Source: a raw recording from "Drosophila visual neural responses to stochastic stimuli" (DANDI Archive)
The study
Two-photon imaging of the optic lobe of living fruit flies viewing visual stimuli. T4 (light edges) and T5 (dark edges) are direction-selective cells that compare signals from neighbouring points in space. The authors altered ion channel expression in single cell types of this circuit to ask how input timing affects speed tuning.

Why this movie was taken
It is one recording of many, not chosen for what it shows. By its label it is a genetic control: female, Tm3 driver with no manipulation. T4 and T5 express GCaMP6f, which brightens as calcium rises. Left: fluorescence, fixed contrast. Right: dF/F against each pixel's 25th percentile in this clip, black -58.2% to white +565.1%, dim pixels damped. The clip covers 0 to 59.69 s in 195 frames, about 0.31 s apart, each averaging 4 raw frames (raw frames 1-780 of 12762), assuming 13 Hz; the series header says 3 Hz, taken to be an error. Stimulus content and times are not stored; scale is not recorded. Frames appear already motion-corrected, so black margins or jumps can occur; stripes or uniform flicker are probably stray stimulus light. The view may be rotated or mirrored.

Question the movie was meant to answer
Where and when, if at all, does calcium change in T4 and T5 cells of a control fly during a visual-stimulus session?

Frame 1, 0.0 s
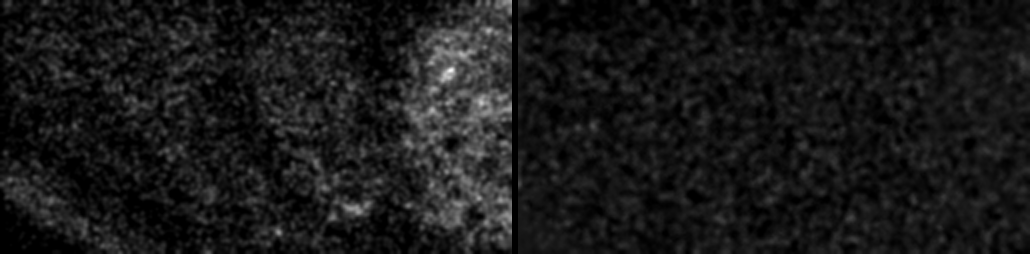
T4 and T5 are the fly's first strongly direction-selective neurons for visual motion. From other work, T4 dendrites in the innermost medulla layer compare inputs from neighbouring columns for light edges, among them fast Mi1 and Tm3 and slower inhibitory cells; T5 dendrites do the same for dark edges in the lobula. Both send axons to the lobula plate, where four layers each receive one preferred direction. Spatially offset inputs arriving with different delays make the cell prefer one direction and a range of speeds, so changing an input's ion channels could shift that tuning. In this control Tm3 is unaltered, so any responses should reflect normal timing.

GCaMP6f reports calcium entering T4 and T5 as they depolarise. Now the cells appear to be near their resting calcium: dF/F is low and grainy throughout, with no layer or cluster standing out. Baseline fluorescence is uneven, with a dense, mottled mass at one side, fainter tissue across most of the field and a thin band at the opposite corner. The brighter mass probably holds more labelled processes or cell bodies, and the dim expanse may include lobula plate terminals, but I cannot assign either yet. Resting brightness reflects indicator amount as well as calcium, so it does not show activity.

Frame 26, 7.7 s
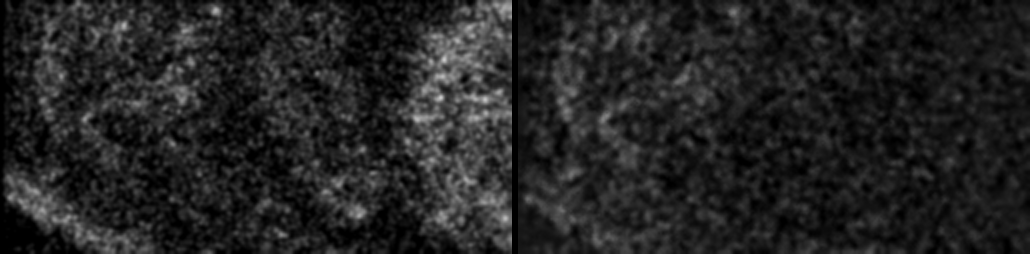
T4 and T5 stayed near resting calcium for about seven seconds, then by 7.7 s one part of the labelled tissue brightened. The rise forms curved bands in the dim tissue on the side away from the dense mass. The thin corner band rises with them, by about as much in absolute fluorescence though less in dF/F, while the dense mass barely changes.

If this is calcium, a patch of T4/T5 processes has begun to depolarise together, as expected when moving edges drive neighbouring columns. Banding would suit axon terminals in lobula plate layers, where cells sharing a preferred direction are grouped, but I cannot identify the layers here.

The diffuse background also starts to rise between 7.4 and 7.7 s, even in unlabelled gaps, as stray light from a brightening screen would. The cells may therefore be responding to the start of a stimulus. Brain movement is a weaker alternative, because the dense mass keeps its position and structure while the bands appear. Calcium should decay in place over a second or less, or recur in the same bands.

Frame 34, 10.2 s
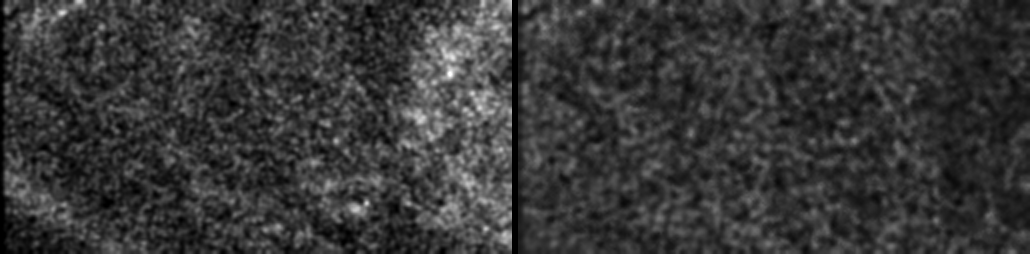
T4/T5 processes in the dim tissue finish a brief, local response that now looks like calcium rather than movement. At 8.0 s the inner curved band is already fading, while one narrow strip of the outer band reaches its peak. The strip dims in place to about half by 8.6 s and is faint by 9.2 s, as calcium and GCaMP6f decay would allow, while the dense mass keeps its structure. A small patch at the field's margin, nearer the dense mass, peaks at about 8.3 s, just after the strip. Neighbouring groups peaking in turn would suit a stimulus crossing retinotopically arranged cells. From 9.5 s another compact spot, in the corner of the field beyond the curved bands, starts a slower rise.

The broad, grainy dF/F rise, which has grown steadily since about 7.4 s, is probably not activity: signal also fills the dark gaps and the corner beyond the labelled band, as stray stimulus light would, and dF/F stays lowest in the dense mass because a constant addition matters least where baseline is high. A steady climb over seconds would suit a bright area spreading across the screen.

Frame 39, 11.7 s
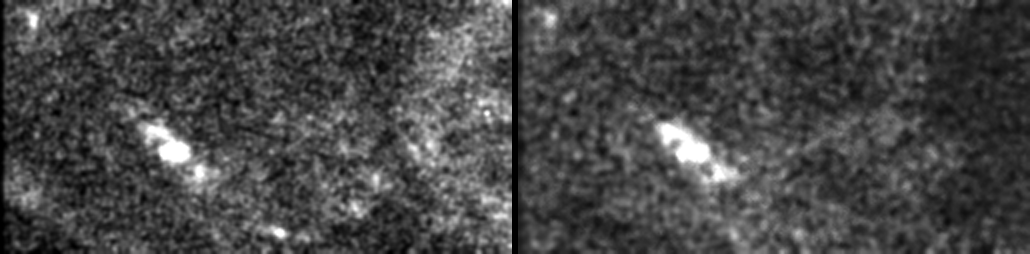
A wave of calcium now travels through T4/T5 processes in the dim tissue, much stronger than the earlier response. At 10.8 s a small site lights up at the end of an oblique strip nearer the dense mass. Activity spreads along the strip by 11.1 s, and by 11.4 s the middle leads. At 11.7 s the peak lies further along, while the starting end has lost most of its dF/F. A separate cluster beside the dense mass rises over the same period and peaks near 11.4 s. By 11.7 s a small site on the dense mass's own border has also brightened.

Such ordered progression fits an edge crossing the visual field and driving retinotopically neighbouring cells in turn. The narrow strip probably belongs to one lobula plate layer, and the cluster to another population viewing the same place. A plane shift would hardly produce this sequence, and the tissue shows no displacement.

The diffuse stray light keeps rising throughout, so the screen is probably brightening as the wave runs. In other work T4 prefers light edges and T5 dark ones [PMC5582866], so a light edge driving T4 is the likelier cause; preferred direction remains unknown.

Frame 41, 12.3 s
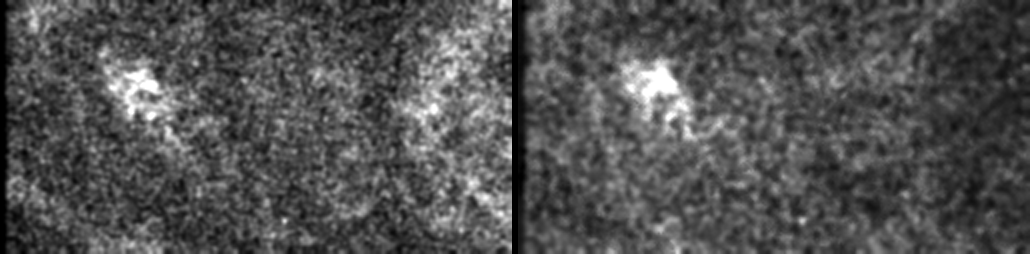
The calcium wave keeps moving through the T4/T5 processes, along the oblique strip and away from its starting end. The site that was brightest at 11.7 s is already dim at 12.0 s, when clusters further along have taken over, and by 12.3 s the peak has advanced again, leaving only a thin, fading tail. Each group is above half its peak for only about 0.6 s, brief enough to suggest transient drive that ends as the edge passes, with GCaMP6f's decay making the tail.

The active patch also broadens and breaks into small clusters, perhaps where terminals of neighbouring columns spread out, or where a second lobula plate layer joins in; I cannot tell which.

Two fainter advances run beside it in the same direction. Weak patches between the strip and the dense mass continue from the cluster that peaked at 11.4 s, and a site on the dense mass's border stays active at 12.0 s, with its peak further along by 12.3 s. Three tissues thus appear to follow one edge in step. The dense mass shows little dF/F, but its high baseline compresses that measure, so it should not be called silent.

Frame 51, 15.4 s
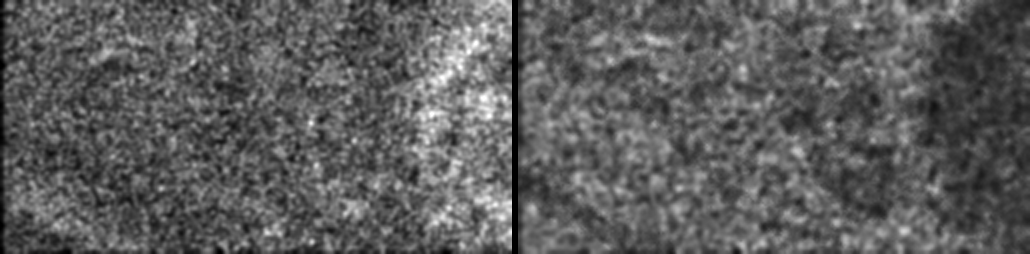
The calcium wave leaves the dim tissue and is followed by a strong response inside the dense mass. By 12.9 s the strip cluster that led at 12.3 s has lost most of its dF/F, while a weaker patch further along is raised; this is nearly gone by 13.2 s. Meanwhile two patches in the dense mass brighten from about 12.6 s, peak at 12.9 to 13.2 s and decay in place by about 14.2 s. One nearly doubles over its local baseline once stray light is discounted. dF/F hardly shows it because the baseline there is high.

T4/T5 processes in this second compartment have therefore also been active. They could be dendrites: T4 dendrites fill medulla layer 10 [PMC7069908], and a bright, dense band of them would suit this tissue, but I cannot confirm the identity. The edge has probably left the part of visual space these cells view.

The stray light climbs through the whole wave and levels off at about 13.8 s, so the response belongs to the period of brightening. The cells are then quiet under a steady bright screen, apart from a thin, faint streak at 15.4 s, too weak to call a response.

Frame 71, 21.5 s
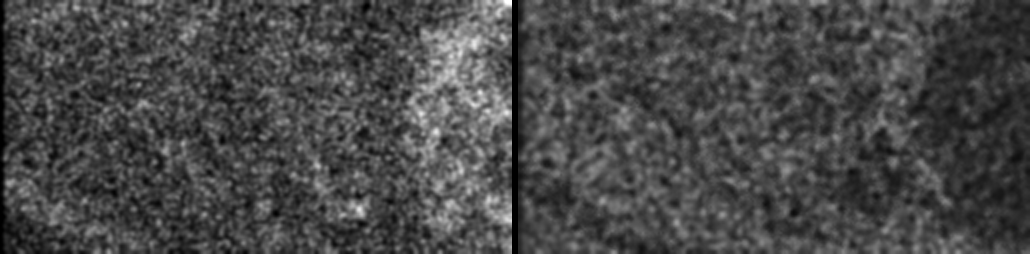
T4 and T5 remain near resting calcium for these six seconds, with no wave or sustained cluster in the dim tissue or the dense mass. The faint streak near the end of the earlier path is still just discernible as a small patch at 16.3 s but has gone by 17.5 s, so it does not grow into a response. Quiet is what motion detectors should show when nothing moves through their receptive fields: without ordered input from neighbouring columns, they are driven only weakly. Calcium near rest does not rule out small or inhibitory voltage changes, which GCaMP6f may miss.

The diffuse stray light stays level and high until about 19.7 s, then falls across the field, by roughly a quarter of its rise at 21.5 s. A bright, unchanging screen thus leaves these cells quiet, which supports tuning to moving edges rather than to brightness itself. The fall suggests that a dark edge is now entering the screen. A thin, faint dF/F line beside the dense mass at 21.5 s could be early activity, but is too weak to count.

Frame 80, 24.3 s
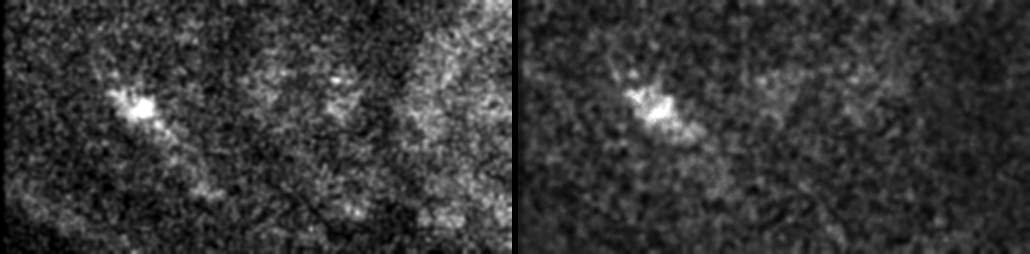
T4/T5 processes carry a second calcium wave, which seems to follow the same route as the first: it starts at the strip's end nearer the dense mass and moves away from it. A small pair of spots at the field's far margin comes first, brightening from 21.8 s, peaking at 22.2 s and fading by 22.8 s, where a patch had peaked at 8.3 s. Strip activity begins at 22.8 s, is strong in small clusters by 23.1 to 23.4 s, spreads along the strip by 24.0 s and peaks further along at 24.3 s. By then the strongest 23.4 s cluster has lost most of its dF/F, leaving a faint tail. Tissue between the strip and the dense mass runs in parallel: a cluster there is active by 23.1 s and its peak advances the same way through 24.3 s.

The shared direction suggests that an edge again crosses the same columns, but now the stray light is falling, where it rose during the first wave. A dark edge driving T5 is therefore the likelier cause, with T5 terminals sharing layers and direction with T4, as known from other work [PMC5582866]. The dense mass shows no matching response so far.

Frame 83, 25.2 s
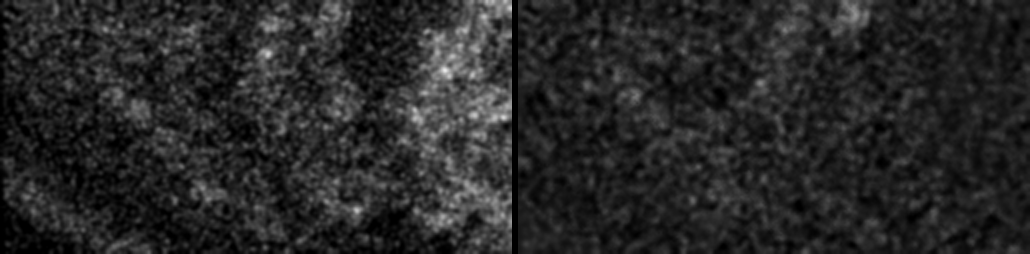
The second calcium wave ends in the strip's T4/T5 processes while its parallel track finishes in the tissue between the strip and the dense mass. By 24.6 s the large active patch has dimmed and broken into small clusters, with a faint halo further along; by 24.9 s almost none of its dF/F remains. The strip's resting fluorescence is still faintly visible in place, so falling calcium explains this loss better than the processes leaving focus. Pixels in the wave fall to half in about 0.4 s, as in the first wave. This is plausible for GCaMP6f, whose half-decay in hippocampal dendrites is about 0.3 s [PMC5138832], so drive probably stops once the edge passes.

In the intermediate tissue, the response that began about when the strip's did continues in the direction the strip's wave took, reaching a small patch at the field's edge by 25.2 s. This parallel progression would suit terminals in another lobula plate layer, or the other side of the same map.

The dense mass shows no rise after this wave. It was active in the period of brightening but not in this one of dimming, as T4 dendrites, which prefer light edges, should behave.

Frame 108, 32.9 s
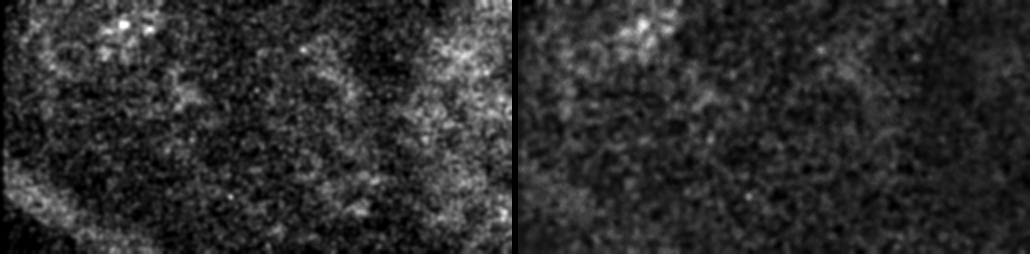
T4/T5 processes fall quiet for about five seconds, then a third stretch of activity begins. The intermediate-tissue response is gone by 26.5 s, apart from weak specks, and no patch stands out through 31.4 s, while the stray light is at its lowest. By 31.7 s two clusters away from the dense mass, a thin curved line and the corner band have brightened together. By 32.9 s the outer cluster dominates and its peak lies nearer the field's edge, while the inner one persists more weakly; patches beside the dense mass and near its upper border, on the side where the earlier waves ended, are also raised.

The curved pattern resembles that at 7.7 s, about 24 s earlier, and again it starts within about 0.3 s of the stray light beginning to rise. A repeating stimulus explains this better than movement, because the dense mass keeps its position and structure throughout. The corner band has joined in both times, so it too probably holds responsive T4/T5 processes.

The bands may mark cells viewing the place where each light edge first appears, or a response to its onset. A steadily dark screen, like the steadily bright one, leaves the cells quiet.

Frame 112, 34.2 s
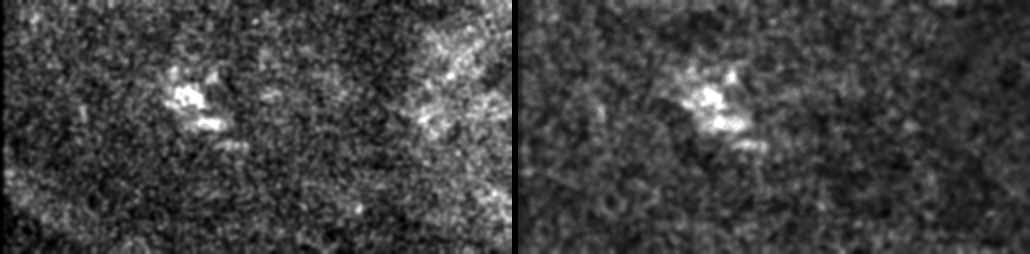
A new, stronger wave starts in T4/T5 processes of the dim tissue as the earlier clusters fade. Along the field's edge, the outer cluster weakens slightly by 33.2 s, and by 33.5 s two more groups nearer the dense mass have joined it. All are much reduced at 33.8 s, when a compact group just inward lights up. By 34.2 s its upper part has dimmed and the peak has moved inward and toward the dense mass, along an oblique line.

This order fits neighbouring columns being driven in turn by an edge, but it runs roughly opposite to the first two waves. If so, a different population, perhaps terminals in a layer preferring another direction, is probably responding to reversed motion. The stray light is rising again, which points to a light edge and T4.

The dense mass responds too: an active patch in it moves the same way as the wave from 33.2 to 34.2 s, again during brightening. Both compartments thus seem to follow the same retinotopic order. The outer cluster falls by about half in 0.3 s, near the usual decay in these waves, so no focus change is needed.

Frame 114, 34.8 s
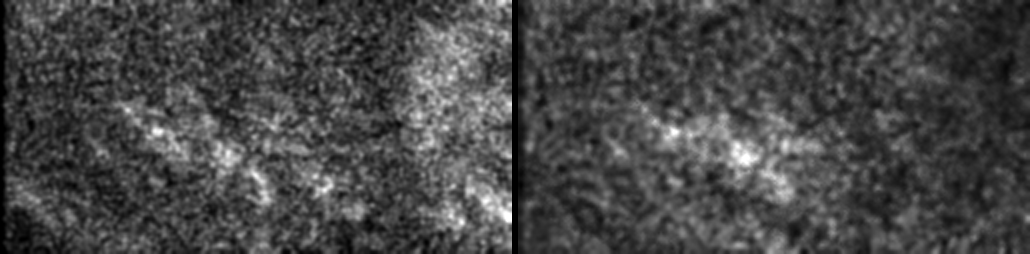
The wave in T4/T5 processes advances one more step toward the dense mass, and its calcium spreads along a longer line. The groups leading at 34.2 s have dimmed or broken into small clusters by 34.5 s, when a compact group further along the oblique line takes over. This supports neighbouring columns being driven in turn, roughly opposite to the first two waves.

By 34.8 s the same group remains the brightest in dF/F but is weaker, and activity already extends beyond it toward the dense mass, so the front is still advancing while the peak lingers. The thin, nearly continuous oblique line in fluorescence is probably the strip itself, partly active.

A small site behind the peak is also raised at 34.8 s, which a single passing edge would not predict; it may belong to another layer. Inside the dense mass the active patch has moved further along as well, matching the wave's direction. Texture changes there are therefore partly calcium, and do not by themselves show a change of focus.

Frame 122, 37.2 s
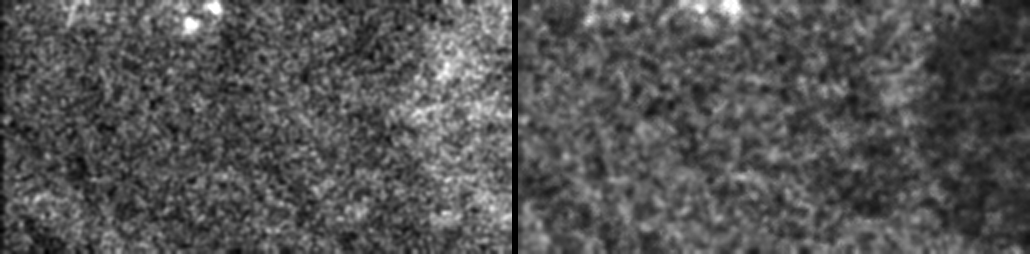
The T4/T5 wave takes a further step toward the dense mass before ending. By 35.1 s the group that led has lost most of its dF/F, and a curved chain of small clusters beyond it is active. This strengthens the case for an edge driving columns in order, roughly opposite to the first two waves. The dense mass's active patch also reaches its furthest point at about 35 s. By 35.7 s only a faint patch remains near the chain's end, and by 36.0 s no group stands out, so the edge has probably left these cells' view.

Two compact, round spots then emerge at the field's margin, away from the wave's path, first hinted at 36.3 s and bright in the same place from 36.6 to 37.2 s. One lies where spots also brightened at 8.3 and 22.2 s, each time while the screen light was changing, and the dense mass keeps its structure. Active terminals or cell bodies therefore explain them better than structures moving into focus.

The stray light pauses during the end of the wave, then climbs again from 36.0 s, so the screen is still brightening as the spots respond.

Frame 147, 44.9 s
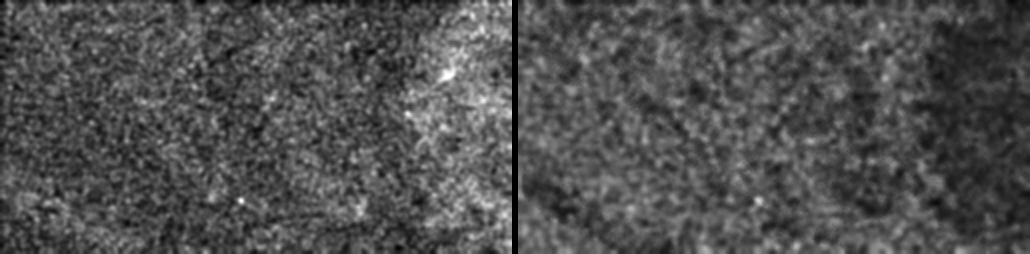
T4 and T5 settle back to resting calcium and stay there, with no wave or sustained cluster in the dim tissue or the dense mass through 44.9 s. The two round spots at the field's margin have dimmed almost in place by 38.5 s and are gone by 39.7 s. Decay over one to two seconds is slower than in the waves, so these cells may have been driven for longer or may clear calcium more slowly, as cell bodies often do.

The earlier waves lasted about two seconds, and nothing comparable appears here. The quiet since about 38.5 s resembles the gap between the first two waves, as expected if the cells wait for motion through their receptive fields. Isolated specks at 39.7 and 44.9 s do not persist.

The stray light reaches a level plateau at about 37.8 s and holds it until about 44 s, as it did between 14 and 20 s, then starts to fall. For the second time, a bright but unchanging screen leaves T4 and T5 silent. The diffuse grain is lowest in the dense mass, again because a constant addition matters least over a high baseline.

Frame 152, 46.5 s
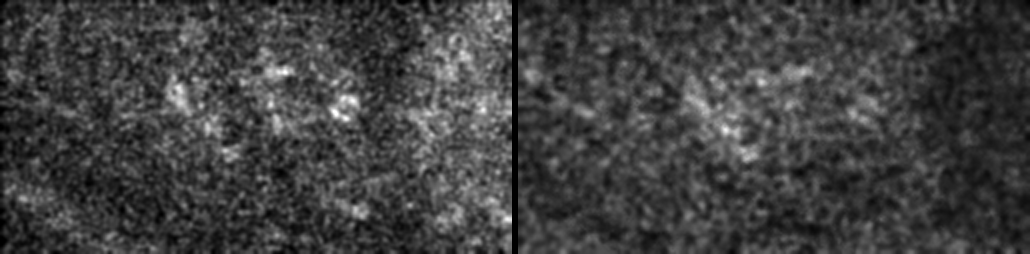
T4/T5 processes start a fourth wave, weaker than the first two, after several quiet seconds. Two patches at the field's margin rise first at 45.5 s. By 45.8 s activity lies slightly further in, and by 46.2 s it forms two separate clusters, one ring-like and one elongated. At 46.5 s the ring-like cluster has dimmed and small sites beyond it lead, the elongated one persists weakly, and a third compact group has appeared closest to the dense mass.

This wave runs from the same margin as the third and in roughly the same direction, though on a path somewhat nearer the dense mass. The first two waves ran the other way. Several groups advance almost in step, perhaps terminals in more than one layer, or a broader row of columns.

The stray light is now falling, where it rose during the third wave. The simplest reading is a pair like the first two waves: a light edge, then a dark edge about 12 s later moving the same way, driving T4 and then T5 of one preferred direction. The dense mass stays inactive, as it did in the second wave.

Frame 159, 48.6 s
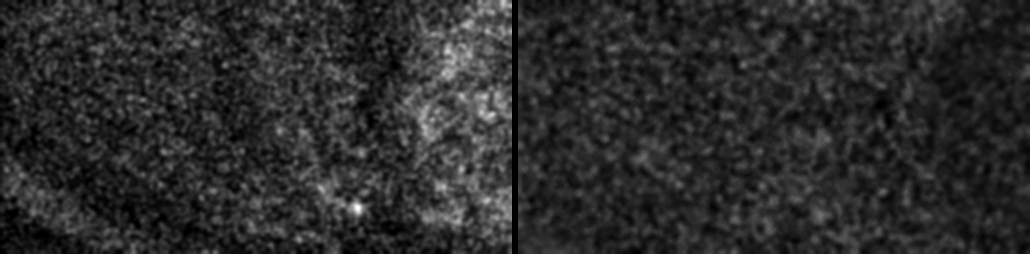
T4/T5 processes carry the fourth wave on alongside the dense mass's border, and it strengthens before ending near the margin opposite its start. The elongated cluster's peak moves further along at 46.8 s. At 47.1 s two neighbouring groups near that margin are strongly active, the clearest stage of this wave. Both stay bright at 47.4 s, with the outer group extending slightly further toward the margin, and nearly all their dF/F is gone by 48.0 s. This order again fits an edge driving neighbouring columns in turn and then leaving their view, though two groups peaking together could belong to different layers.

One compact spot, at the end of the group nearer the dense mass, brightens sharply at 47.1 to 47.4 s and then stays bright in fluorescence through 48.6 s with little dF/F. It has flared in each earlier wave and is bright even when the cells are quiet, so it is probably a strongly labelled structure that also responds, rather than one that remains active.

The stray light falls throughout this wave and is still falling at 48.6 s. The dense mass again shows no response during dimming.

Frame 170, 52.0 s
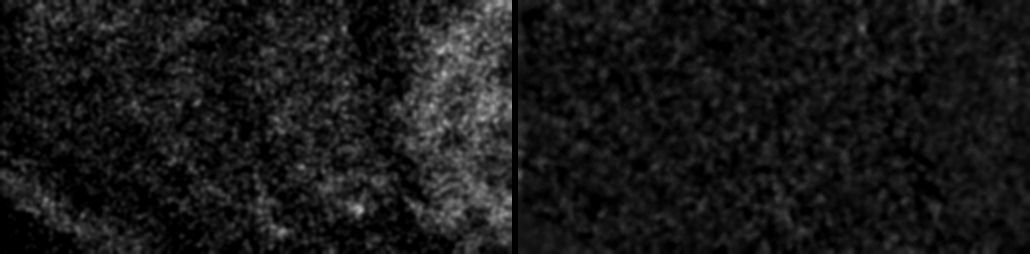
T4 and T5 return to resting calcium and stay there for the rest of this interval, with no wave following the fourth. A weak patch around the compact spot rises again from 48.9 s, where the last wave ended, and is gone from dF/F by 49.8 s. It comes as the screen light completes its fall, so it could be a small late response, but it is too faint to be sure. A thin streak at 51.4 s is equally weak. The quiet fits cells that lack ordered motion input, as in the earlier gaps.

The compact spot persists in place through 52.0 s, dimmer but still without clear dF/F, which supports a strongly labelled structure over ongoing activity.

The stray light reaches its floor by about 51 s, as the gaps between labelled tissue darken. Across the movie so far, the cells have been quiet at both the bright and the dark level and active only while the light was changing, as detectors of moving edges should be.

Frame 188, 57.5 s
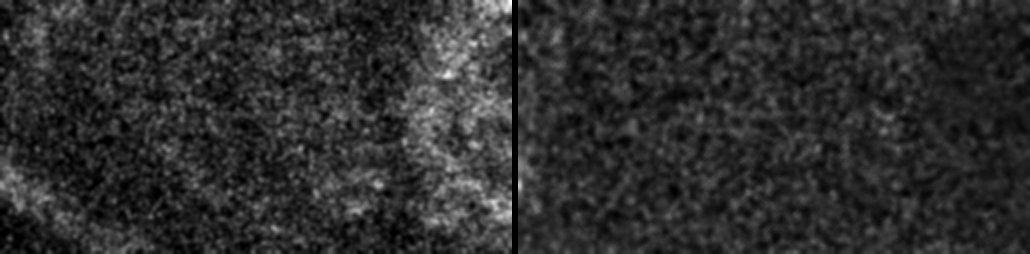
T4/T5 processes stay near resting calcium through 55.4 s, then show a weak, brief change far from the dense mass. At 55.7 s faint curved bands and a patch between them rise in dF/F, together with the corner band. By 56.6 s only a thin streak near the field's margin remains clear in dF/F, and at 57.5 s little stands out above the grain.

The curved pattern resembles those near 7.7 and 31.7 s, so its return about 24 s later each time supports a repeating stimulus sequence driving the same cells. In the outer curved band the response is a little over half as strong as before; in the corner band it is close to the first, though weaker than the second. The dense mass keeps its structure, so a focus shift is not needed.

As at 7.4 and 31.7 s, the stray light begins to rise just as the bands appear, and it climbs steadily from then on. The bands are thus linked to the start of brightening and not to dimming. No new wave has started by 57.5 s.

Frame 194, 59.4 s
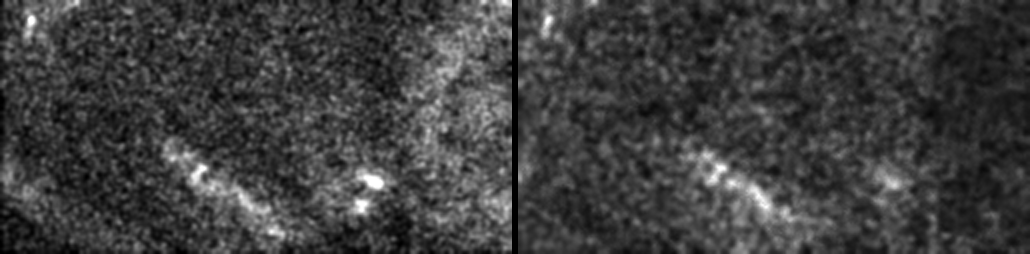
T4/T5 processes in the oblique strip start a fifth wave, apparently on the route of the first two. Small sites light up at the strip's end nearer the dense mass at 58.8 s, activity spreads inward by 59.1 s, and by 59.4 s most of the strip is active, with its leading part furthest from the dense mass. The cluster beside the dense mass also brightens, as it did during the first wave.

The first wave began at 10.8 s, about 48 s earlier, and both followed curved-band activity by about 3 s. Both also ran while the stray light was rising, so a light edge moving the same way has probably returned, driving the same neighbouring columns in the same order. The full sequence then takes two light cycles: one direction, then the other.

A spot at the far margin grows gradually from about 58 s. The same spot rose slowly from 9.5 s to a peak near 11.7 s, so this is probably a repeated, slower calcium response. The dense mass keeps its position and structure, which leaves little reason to invoke a change of focus.

